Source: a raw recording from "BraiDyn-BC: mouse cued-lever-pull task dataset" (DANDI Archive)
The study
Water-restricted, head-fixed mice learn over 15 sessions to pull a lever with the right forelimb within 1 s of a tone and hold it for water, while the dorsal cortex is imaged. The collection (25 mice, also filmed at rest and under anaesthesia with sensory stimulation) was made to relate cortex-wide activity to movement and learning.

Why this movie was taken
One excerpt, not chosen for its content, from training day 3 of female VG1-GC#125 (VGluT1-Cre::Ai162, 199 days), awake. GCaMP6s in excitatory neurons reports population calcium, not single cells, through intact skull. Left panel: blue-excited fluorescence. Right: blue minus violet dF/F against each pixel's 25th percentile, -7.3% (black) to +42.5% (white); some blood-flow signal remains on vessels. Olfactory bulbs top, visual cortex bottom, left hemisphere left. 199 frames, 0-59.4 s, 9 raw frames averaged each (about 0.3 s), so faster changes are blurred; scale not recorded. Tones followed by successful pulls at 3.9, 17.4, 32.1 s; water at 4.3, 17.7, 32.5 s. Many other pulls occur without a tone; licks often accompany pulls. Load-sensor body movement is mostly 0.1-1.4, but 4.9 in the last 2 s (1 = session average).

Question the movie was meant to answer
Does activity across the dorsal cortex change around tones, pulls, licks, water and body movement, and if so where and when?

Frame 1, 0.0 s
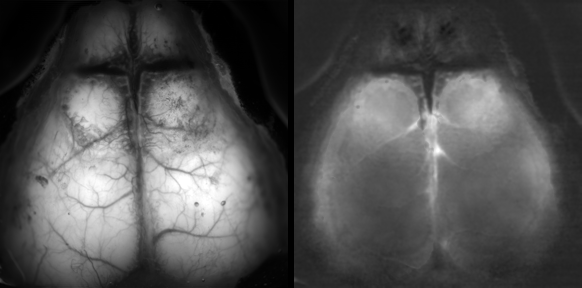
The system is the dorsal cortex of an awake mouse: two hemispheres running from frontal motor areas behind the olfactory bulbs, through limb, trunk and whisker somatosensory cortex, to retrosplenial cortex along the midline and visual cortex at the back. Its VGluT1 excitatory neurons carry GCaMP6s. When they fire, calcium enters and the indicator brightens, outlasting the spikes by hundreds of milliseconds, so each patch sums many cell bodies and processes, probably weighted to the upper layers. In other work, frontal and orofacial motor areas engage during reaching and licking, and movement often recruits cortex broadly. On day 3 the tone–pull–water association is presumably still forming, and the movie tests which areas change around each event.

Now, almost 4 s before the first rewarded tone, the cortex is unevenly active. Frontal cortex is raised on both sides by about 25%, and the lateral margins by somewhat less, while central, parietal and medial posterior cortex lies closer to baseline. The lever and lick sensors both register at 0.0 s, so an uncued pull with licking is the likeliest source; one frame cannot separate the two. The brightest structures, the midline sinus and its tributary veins, most likely carry uncorrected blood signal rather than neuronal calcium.

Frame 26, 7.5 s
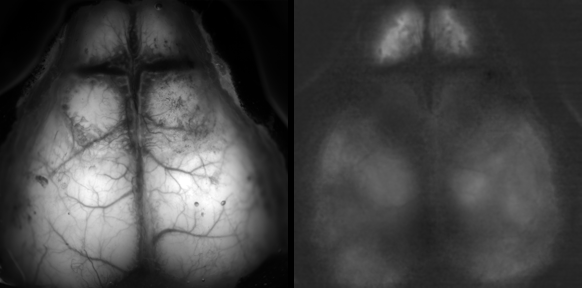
Around the first rewarded pull, activity moves through the cortex in sequence rather than rising everywhere at once. The opening frontal activity collapses to near or below baseline within about a second. Weak frontal and posterolateral activity returns at 2.4–3.6 s, before the tone and with no pull or lick registered, so that part is neither tone-evoked nor explained by the sensors. Just after water, anterolateral frontal cortex and the lateral margins are strongly active on both sides, peaking at 4.8 s, as the lever is pulled (from 4.3 s) and licking starts (4.4 s); the pull, orofacial movement and its feedback could all contribute.

Paired central-to-parietal patches, probably hindlimb, trunk or forelimb somatosensory cortex, then outlast the frontal response. They do not simply peak and decay: they hold a plateau of about 12–17% from about 5.1 to 7.2 s, as long as the lever bout lasts (to 7.0 s), and are only now fading, with lateral sensory cortex modestly active. Sustained limb or postural feedback during the hold would explain that duration; the load sensor is near its session average.

The olfactory bulbs brighten as frontal cortex quiets, as they did at 1.2 s. Sniffing-related activity is possible, but residual blood signal could contribute. The midline sinus rises and falls with the frontal response.

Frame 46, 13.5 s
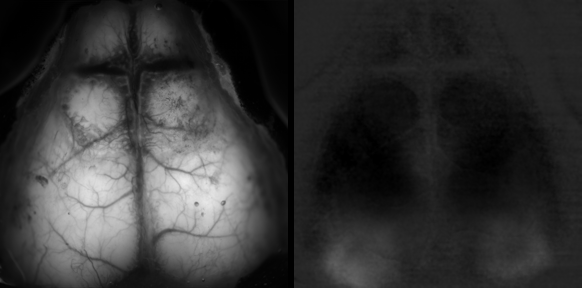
The cortex produces two widespread bursts with no rewarded tone nearby, so such recruitment needs neither a rewarded cue nor fresh water. Before them, the parietal patches fade and activity shifts to medial frontal and midline retrosplenial cortex (8.4 s), areas often coactive as nodes of the rodent default-mode network (PMC9931216), before most areas fall to or below baseline.

By 9.9 s frontal cortex and the lateral margins rise steeply in both hemispheres, peaking at 10.2 s, when the lever and lick sensors register an uncued pull with licking; the rise starts about one sample before the sensors. By 11.4 s frontal and lateral cortex have dropped, while the central-parietal patches, stronger on the left, and visual cortex, stronger on the right, remain raised. This resembles the rewarded sequence, pointing to movement and its sensory feedback.

At 12.3 s frontal, parietal and especially right lateral cortex burst again for a single sample, with visual cortex left near baseline. Neither lever nor lick sensor registers anything, so an unmeasured movement such as whisking, or internally generated activity, must be considered.

Now frontal-to-parietal cortex is very low while visual cortex is modestly raised. Values below baseline need not mean active inhibition; imperfect blood correction could contribute. The bulbs and frontal cortex are both low at 9.6 s, so they do not strictly alternate.

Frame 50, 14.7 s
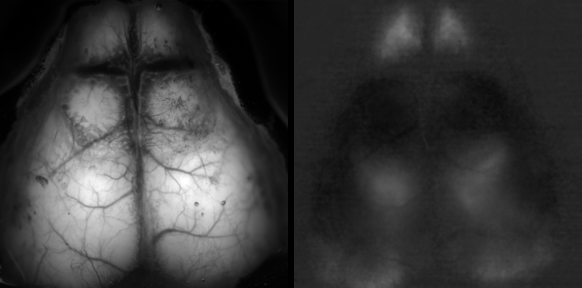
Another near-global burst crosses the dorsal cortex, over 3 s before the next rewarded tone, so it is again unexplained by rewarded cue or water. By 13.8 s, one sample after the low state, almost all cortex in both hemispheres is active. A brief uncued pull is registered at 13.7–14.0 s with a lick contact at 13.9 s, so movement is the likeliest trigger. Unlike earlier bursts, however, visual cortex, already modestly raised before the pull, responds at least as strongly as frontal cortex, so visual input or an arousal shift may add to it. The bulbs stay near baseline at the peak, arguing against a simple illumination flash.

Most areas return toward baseline by 14.4 s, and frontal cortex is below it at 14.7 s. GCaMP6s usually decays more slowly, so residual blood absorption may sharpen the drop.

The paired parietal patches are already active during the burst and stand out because they fade more slowly, consistent with somatosensory feedback that outlasts the pull. The bulbs brighten as frontal cortex falls, repeating a sequence that sniffing or residual blood signal could produce.

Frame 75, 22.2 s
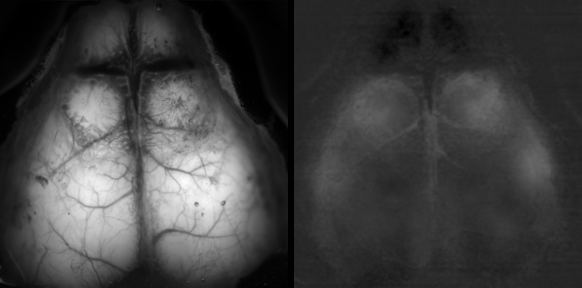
The second rewarded trial repeats the main sequence of the first, this time from a quiet cortex. After the uncued burst, visual cortex falls well below baseline (15.9 s), and just before the tone (17.1 s) nearly all areas are at or slightly below it. Frontal cortex and the lateral margins peak at 18.0–18.3 s, within 0.6 s of water, as the lever is pulled and licking begins. By 18.6 s both hemispheres are broadly active and the frontal lead is already fading. The midline sinus is brightest, probably from residual blood signal. Tone, pull and water fall too close together to separate here.

The paired parietal patches climb through the lever bout (17.7–19.8 s), stand out from 19.2 s as medial frontal cortex quiets, hold about 14–16% until 20.1 s, and are nearly gone by 21.0 s. As in the first trial they last as long as the pull, which favours sustained limb or postural feedback over a fixed delay after water.

Now anterolateral frontal and lateral, probably orofacial, sensory cortex rise without a rewarded cue, slightly more strongly on the right, while the patches stay quiet. An uncued pull registers at 22.2 s during a long licking bout, so either could explain this. The bulbs are dark again.

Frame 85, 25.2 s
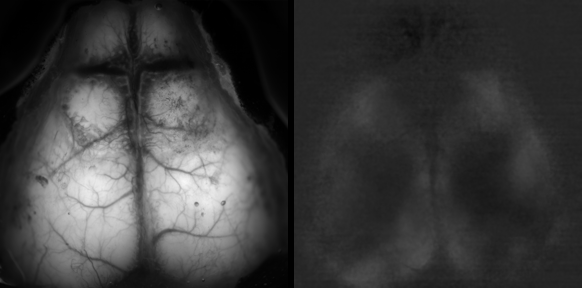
The frontal and lateral rise was the front of another whole-cortex burst, about 5 s after water and well before the next tone. It coincides with an uncued pull (22.2–22.9 s) within a licking bout. At 22.5–22.8 s both hemispheres are active, strongest anterolaterally in frontal cortex, with the midline sinus again brightest. The parietal patches, quiet at 22.2 s, appear within this burst. They sharpen at 23.1 s as medial frontal cortex drops, and stand out at 23.7 s beside right posterolateral and visual cortex. This frontal-to-parietal order around a pull without water weakens a reward explanation for the patches and favours limb or postural feedback.

By 24.3 s nearly all cortex is close to baseline or below while the bulbs stay bright, so they outlast the patches. Post-movement sniffing or delayed blood signal could explain this.

Now the bulbs are dark, and anterolateral frontal, retrosplenial and medial posterior cortex rise weakly around still-low central-parietal cortex, resembling the pattern at 8.4 s only in its midline part.

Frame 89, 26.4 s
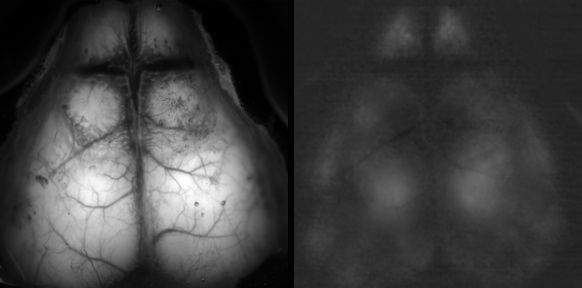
The cortex fires another whole-cortex burst, almost 8 s after water and over 6 s before the next tone, so again with no rewarded cue nearby. A brief uncued pull is registered at 25.5–25.9 s within a licking bout. Weak anterolateral frontal activity at 24.9–25.2 s came just before it, so that moment was probably the lead-in to a movement rather than a pause between movements. By 25.5 s frontal cortex and the lateral areas are intensely active on both sides, near 40%, while central-parietal cortex reaches about 25% and visual cortex under 10%. That bias suits a forelimb pull or licking better than a visual drive. Whole-body load is low (0.3), so burst size does not follow body movement.

Frontal activity falls by about a third by 25.8 s, when the midline sinus and its tributaries become brightest. This slight vascular lag suggests residual blood signal.

The paired parietal patches are already active at the frontal peak and only decline, standing out now, about 1 s later, because frontal cortex nears baseline first. Slower decay or sustained feedback therefore explains them here without a delayed input. The bulbs brighten alongside them, again late.

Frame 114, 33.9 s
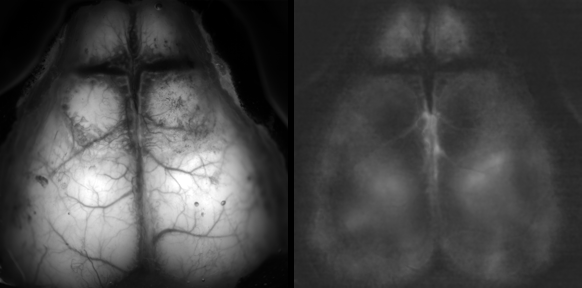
The cortex repeats the frontal-to-parietal sequence twice here, once uncued and once rewarded. From a state below baseline at 27.6 s, frontal cortex jumps to about 24% at 27.9–28.2 s with an uncued pull (27.9–28.5 s). The parietal patches, near zero at 27.9 s, rise only afterwards to about 9–11% by 28.8 s, so here they follow by a delayed input rather than slower decay. At 30.0 s left posterolateral, perhaps visual or whisker, cortex is active almost alone, so not every episode recruits both hemispheres.

In the third rewarded trial, frontal activity again starts before the cue. At 31.2–31.5 s, up to 0.9 s before the tone, anterolateral frontal cortex, the lateral margins and visual cortex, stronger on the left, are raised around low parietal cortex. Neither lever nor lick sensor registers and body load is very low, so this part is not tone-evoked; anticipation or a small unmeasured movement could explain it.

By 32.7 s, 0.2 s after water and during the pull, nearly the whole dorsal cortex is active and frontal cortex leads. Now, with the lever still pulled, medial frontal cortex has fallen, while the paired parietal patches stand out and the bulbs have brightened. The right patch extends anterolaterally. Because this is ipsilateral to the pulling limb, right-forelimb feedback alone is unlikely; broader limb or postural feedback fits better. The sinus remains bright, probably residual blood signal.

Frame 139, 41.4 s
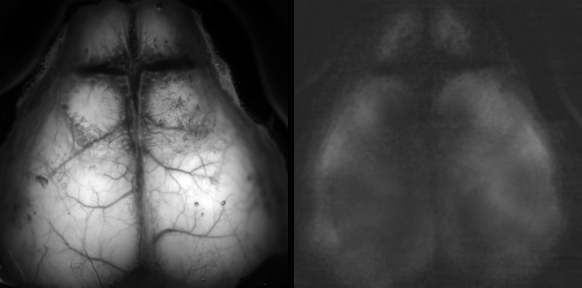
The cortex finishes the third rewarded response by shifting activity backward, then runs through three uncued pulls separated by quiet spells. By 35.1 s, 2.6 s after water, frontal cortex is near baseline and the parietal patches are fading, while lateral sensory and visual cortex are active, more on the right; the bulbs stay bright. Nearly all cortex is low at 36.3 s.

With a brief pull at 36.4–36.7 s, frontal cortex rises weakly and the sinus brightens, then parietal patches and visual cortex on both sides peak at 36.9–37.2 s. Right visual cortex stands out at 37.8 s because it started higher and fades last, so it is the tail of this bilateral, pull-linked event. At 38.1 s activity shifts to medial frontal and retrosplenial cortex along the midline. After the next pull (38.5–38.8 s), frontal, lateral and parietal cortex are active on both sides at 39.0 s, but paired lateral areas, perhaps whisker cortex, stay low. This favours limb, postural or orofacial drive over uniform arousal.

Cortex is low again at 40.2 s. A momentary pull at 40.6 s, without lick contact, is followed by anterolateral frontal and lateral activity peaking at 41.1 s, more on the right in frontal cortex, and now fading. The sinus brightened only at 40.8 s, so it is briefer than the frontal response.

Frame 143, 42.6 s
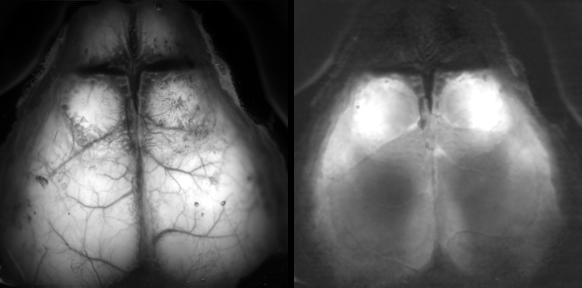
The cortex launches one of its strongest frontal bursts so far, about 10 s after the last water and with no rewarded cue nearby. The sensors record an uncued pull at 42.5–43.0 s with licking from 42.7 s. The frontal and lateral response to the previous brief pull did not build directly into it: it kept falling and was nearly gone by 42.0 s, leaving posterior visual cortex modestly raised, clearly more on the left.

At 42.3 s retrosplenial cortex brightens beside the midline, with only faint frontal activity. By 42.6 s anterolateral frontal cortex reaches the top of the display range in both hemispheres, with the lateral margins strong and central-parietal cortex, especially on the left, lagging. That bias fits the pull and licking better than uniform arousal; the bilateral peak suggests more than right-forelimb control alone.

The blue-excited fluorescence rises as much as the corrected signal and the image barely shifts, so brain motion explains little of the peak, and the dark bulbs argue against a general brightening. The parietal patches have not yet appeared.

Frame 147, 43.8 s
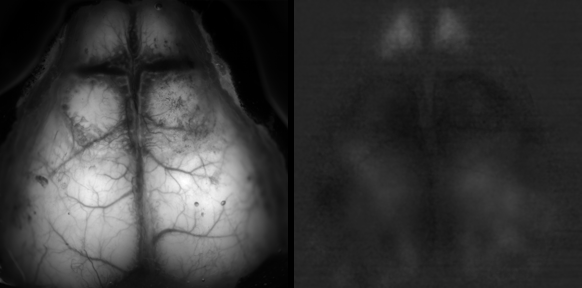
The cortex hands this uncued burst from frontal to parietal areas within about a second, repeating the rewarded sequence without tone or water. Anterolateral frontal activity falls by about a quarter by 42.9 s and nearly two-thirds by 43.2 s, when activity has evened out and visual cortex at the posterior edge is prominent on both sides. The paired parietal patches then emerge, the right one stronger, and stand out at 43.5 s beside right posterolateral cortex as medial frontal cortex drops to baseline.

The left patch lies where cortex was dimmest at the frontal peak and brightens modestly by 43.2 s, so slower decay alone does not explain it here. This favours a delayed input, probably limb or trunk feedback from the pull that ended at 43.0 s.

Now frontal cortex is below baseline and the patches are fading. So fast a fall is quicker than GCaMP6s usually shows; it is equally fast in the blue-excited fluorescence alone, so the subtraction does not create it, although blood absorption may deepen it. The bulbs brighten late again and outlast the patches, as after the 22.8 s burst.

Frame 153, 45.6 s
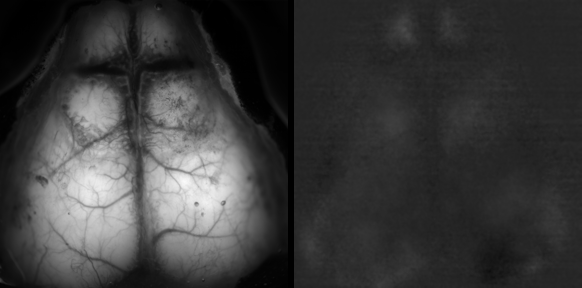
The cortex now produces a different event: a focal, paired response rather than another broad frontal-to-parietal sequence. As the parietal patches fade, left lateral cortex is among the lowest areas at 44.1 s. By 44.4 s a lateral site, probably whisker or secondary somatosensory cortex, and a smaller medial frontal site, perhaps whisker motor cortex, light up together in both hemispheres, much stronger on the left (about 17%).

The lever sensor registers a momentary deflection at 44.4 s, without a lick, so this is the cortical correlate of a very small movement or contact. The left bias, opposite the pulling limb, fits a right-sided touch or movement. In other work whisker touch reaches S1 and S2 almost simultaneously and then whisker motor cortex (PMC6972923), so whisking or whisker contact accompanying the deflection is a good guess; the lateral site could also include auditory cortex responding to a sound.

Activity spreads weakly into right posterolateral cortex by 44.7 s, then fades by 45.3 s. This gradual decay suits GCaMP6s better than the earlier abrupt drops, and the still-dim parietal areas argue against general arousal.

Now only faint medial frontal activity returns, right visual cortex dips locally, and the bulbs are fading.

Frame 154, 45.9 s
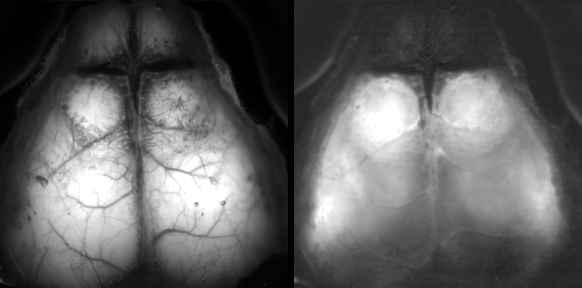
The cortex ignites another frontal and lateral burst, over 13 s after the last water and with no rewarded cue nearby, as an uncued pull is registered (from 45.9 s) with licking from 46.0 s. Within one 0.3 s sample, near-baseline frontal cortex becomes intensely active on both sides, reaching the top of the display range on the left. The faint medial frontal activity at 45.6 s borders this peak, so it may have been the burst's onset or motor preparation.

The left bias, opposite the pulling limb, suits right-forelimb control better than the more symmetric 42.6 s burst did. The lateral margins are also strong, brightest posterolaterally on the left near the site active at 44.4 s, so whisker or orofacial movement may contribute.

Central-parietal cortex rises moderately, without distinct late patches yet, while visual cortex stays near baseline. That gradient and the dark bulbs argue against uniform arousal or an illumination change. The blue-excited fluorescence brightens by a similar 35–45% and the sinus is not dominant, supporting a largely neuronal calcium rise.

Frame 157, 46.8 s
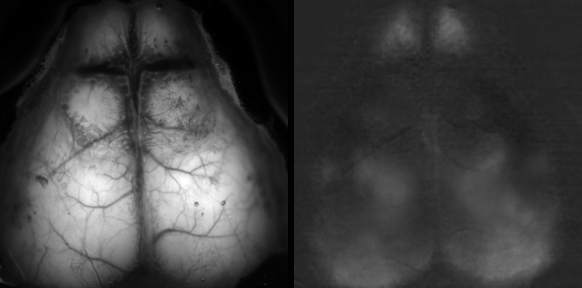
The cortex passes from the frontal burst to parietal and visual activity within 0.9 s, again without a rewarded tone or water. Frontal cortex loses about 40% of its signal by 46.2 s, as the pull ends, and about three-quarters by 46.5 s, when the paired parietal patches stand out. Unlike after the 42.6 s burst, both patches were already active at the frontal peak and only decline, so slower decay or sustained feedback explains them as well as a delayed input.

Visual cortex, near baseline at the peak, does rise late on both sides, stronger on the right. Visual input or a movement-related signal could drive this. The right patch keeps a separate anterolateral focus, perhaps forelimb somatosensory cortex, despite being ipsilateral to the pulling limb.

Frontal cortex is now near baseline. The fall is quick for GCaMP6s but equally quick in the blue-excited fluorescence alone, so the violet subtraction does not create it. The bulbs brighten late again, probably from sniffing or residual blood signal.

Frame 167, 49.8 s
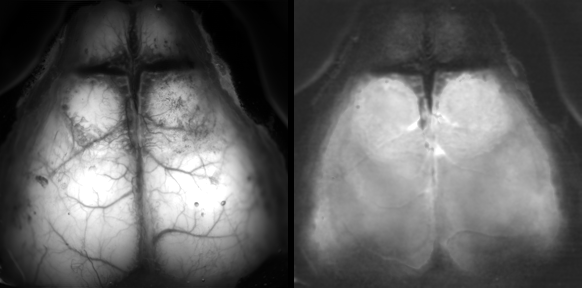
The cortex goes quiet after the uncued burst, makes one focal paired response, then fires another whole-cortex burst, over 17 s after the last water and with no rewarded cue nearby. Frontal and lateral cortex fall well below baseline by 47.4 s while visual activity lingers.

At 48.0–48.3 s the lateral sites, probably whisker or secondary somatosensory cortex, light up with weaker medial frontal and retrosplenial activity, around a momentary lever deflection at 48.1 s without a lick. This resembles the 44.4 s pairing but is weaker and by 48.3 s stronger on the right, so the favoured side is not fixed; a small movement with whisker touch remains a good guess.

Central-parietal, then visual cortex drop below baseline by 49.2 s. Within 0.6 s, nearly all cortex except the posterior visual edge is active, strongest in frontal cortex on both sides. The rise is under way at 49.5 s, about one sample before the sensors register a pull (49.8–50.2 s) with licking, so part of it is probably motor preparation or earlier unmeasured movement. The blue-excited fluorescence brightens too, with little image shift, supporting a real calcium rise, although vessels add blood signal. The bulbs faded beforehand and stay comparatively dim.

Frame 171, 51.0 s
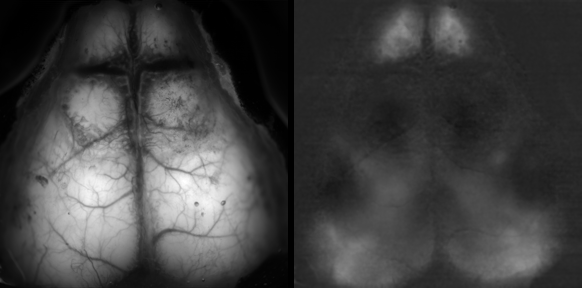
The cortex again passes a burst backward, this time ending with visual cortex rather than the parietal patches as its most active region, with no tone or water. Frontal activity loses about 40% of its signal by 50.1 s, as the pull ends, and about two-thirds by 50.4 s, while the posterior visual edge, least active at the peak, fills in on both sides. The parietal patches stand out at 50.4–50.7 s and are now fading, while posterolateral visual cortex has stayed bright. Its rise from near baseline means a delayed input, perhaps visual or movement-related, rather than slow GCaMP6s decay. A small right anterolateral focus, perhaps forelimb cortex, recurs as after the 45.9 s burst.

Paired frontal spots and lateral, probably whisker, areas now fall to baseline or just below. Their symmetry suggests real drops in local activity, though blood correction could deepen them.

The bulbs keep brightening through 51.0 s as the sinus fades, so the two do not share one simple blood signal; sniffing or a slower blood change remains possible.

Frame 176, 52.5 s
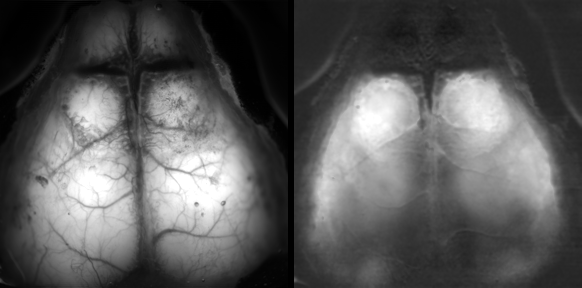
The cortex goes quiet, then fires another frontal and lateral burst 20 s after the last water, with no rewarded tone nearby. It is the fourth such burst in about 10 s (after 42.6, 45.9 and 49.8 s), and each one coincides with a registered uncued pull and lick contact, so the mouse is repeating movement attempts rather than responding to reward.

Visual activity fades by 51.6 s, lingering slightly on the right, while frontal and lateral cortex fall well below baseline on both sides although the lick bout continues, so licking alone does not keep them raised. The lateral, probably whisker, areas remain lowest at 51.9 s. By 52.2 s weak activity returns in frontal, left parietal and right lateral cortex, just before the pull at 52.5 s, so it is probably preparation or the burst's onset caught within that averaged sample.

Now frontal cortex is intensely active on both sides, slightly more on the left, opposite the pulling limb. Parietal cortex rises moderately, while most visual cortex stays low except small posterior foci already present at 52.2 s. The bulbs fell below baseline before the burst and stay dark, arguing against an illumination flash, and the image shifts too little for motion to explain the burst.

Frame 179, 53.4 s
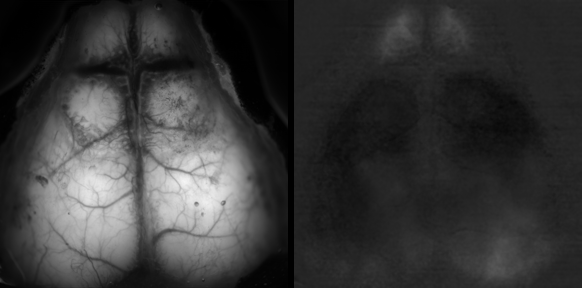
The cortex ends this uncued burst within 0.9 s, and the backward shift is weak this time. Frontal cortex loses about half its signal by 52.8 s, as the pull ends, leaving frontal, lateral and parietal areas nearly even. The paired parietal patches stand out faintly at 53.1 s, the right one broader, and are almost gone now. They were already active at the frontal peak and only decline, so slower decay or brief feedback explains them without a delayed input.

Right visual cortex, dim at 53.1 s, brightens locally now while the left barely does. This is a separate late response, perhaps to left-eye input or spontaneous, and weaker than the bilateral one near 51 s.

Frontal and lateral cortex are below baseline, lowest anterolaterally on the right. GCaMP6s should fall more slowly, so residual blood absorption probably deepens the drop; the undershoot is larger still in the blue-excited fluorescence before correction. The bulbs brighten from 53.1 s, again as frontal cortex falls.

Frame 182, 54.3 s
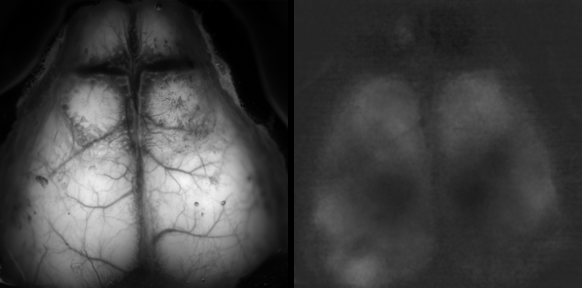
The cortex goes quiet deeply but briefly, then frontal and lateral areas start up again nearly 22 s after the last water, with no rewarded cue nearby. Frontal and lateral cortex sink further by 53.7 s, and low activity extends into parietal cortex by 54.0 s.

During this low spell, visual activity changes sides: the right focus fades while a left posterior focus grows by 54.0 s and persists. This weakens left-eye input as a full explanation for the right response; changing visual input or spontaneous activity in each hemisphere could explain both.

Now frontal cortex and the lateral areas, probably orofacial or whisker cortex, rise moderately within one 0.3 s sample on both sides. The parietal patch regions stay near baseline, as at 22.2 s. Unlike at 22.2 s, neither the lever nor the lick sensor registers anything and body load is among the lowest of the excerpt (0.2), so a pull or lick is not the driver here; whisking, another unmeasured movement or internally generated activity could be. The sinus stays dark, so blood signal there does not dominate this rise. The bulbs have faded, the right one first.

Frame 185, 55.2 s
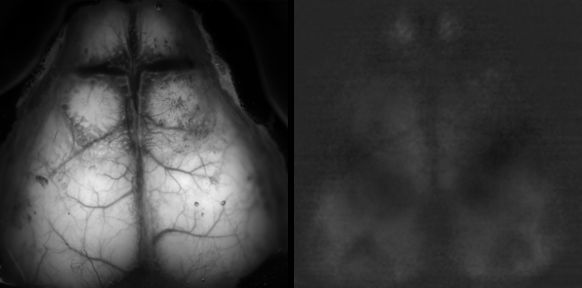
The frontal and lateral rise at 54.3 s was the lead-in to another near-global burst, 22 s after the last water and with no rewarded cue nearby. By 54.6 s frontal cortex, lateral areas and visual cortex are all intensely active in both hemispheres, with the posterolateral areas matching frontal cortex. No pull or lick is registered and body load is very low (0.2), so even one of the largest bursts needs no measured movement, as at 12.3 s. Arousal, whisking or another unmeasured movement, or internally generated synchrony could drive it; brief abnormal cortex-wide discharges, reported in some other GCaMP6 lines (PMC5604087), cannot be excluded. The strong visual part, unlike the bursts at 45.9 and 49.8 s, suggests broad arousal or added visual input.

Central-parietal cortex is among the least active at the peak, and no paired patches emerge as the rest falls evenly by 54.9 s. The late parietal response is therefore not an obligatory echo of a burst, and its absence without a pull or body movement fits a limb or postural feedback signal.

Now most cortex is near baseline, with faint posterior activity. The blue-excited fluorescence rises as strongly and the sinus stays dimmer than the cortex beside it, so motion and vascular signal explain little of the peak. The bulbs brighten weakly and late again.

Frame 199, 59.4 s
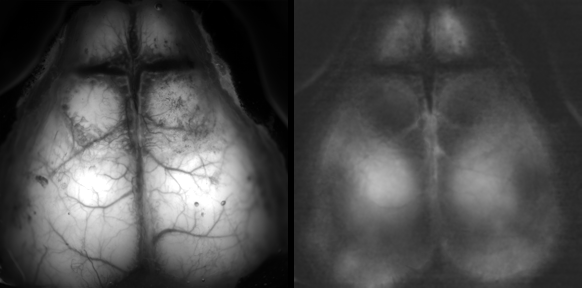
The cortex ends the movie with the paired parietal patches dominating for almost 2 s, just as the load sensor reports body movement almost five times the session average. Across the preceding 58 s, 2 s averages of patch activity already rose and fell with that sensor (r about 0.8) while frontal activity hardly did, so this is strong evidence that they carry trunk or limb signals. A lever bout (57.9–59.4 s) and licking (56.1–59.3 s) coincide, however, so sustained pulling, central commands or arousal could contribute. Water came over 25 s earlier.

Frontal, lateral and parietal cortex first sink far below baseline at 55.8 s. A brief pull with licking at 56.1–56.3 s then brings a weak burst: frontal and retrosplenial cortex and the sinus peak at 56.4 s, and both patches, stronger on the right, with the posterior visual edge, by 56.7 s. The patches fall by about half at 57.0 s, then return with visual cortex at 57.6 s, just before the lever bout registers. Both plateau from 58.2 s, the left one brighter and brightest now, as visual activity declines. Parietal blue-excited fluorescence holds about 14–18%, supporting a real calcium rise.

Anterolateral frontal cortex stays low until a slight rise now, so sustained patch activity need not accompany strong frontal activity. The bulbs brighten by 57.3 s, before the patches return, perhaps with sniffing; vessel signal suggests blood contributes.

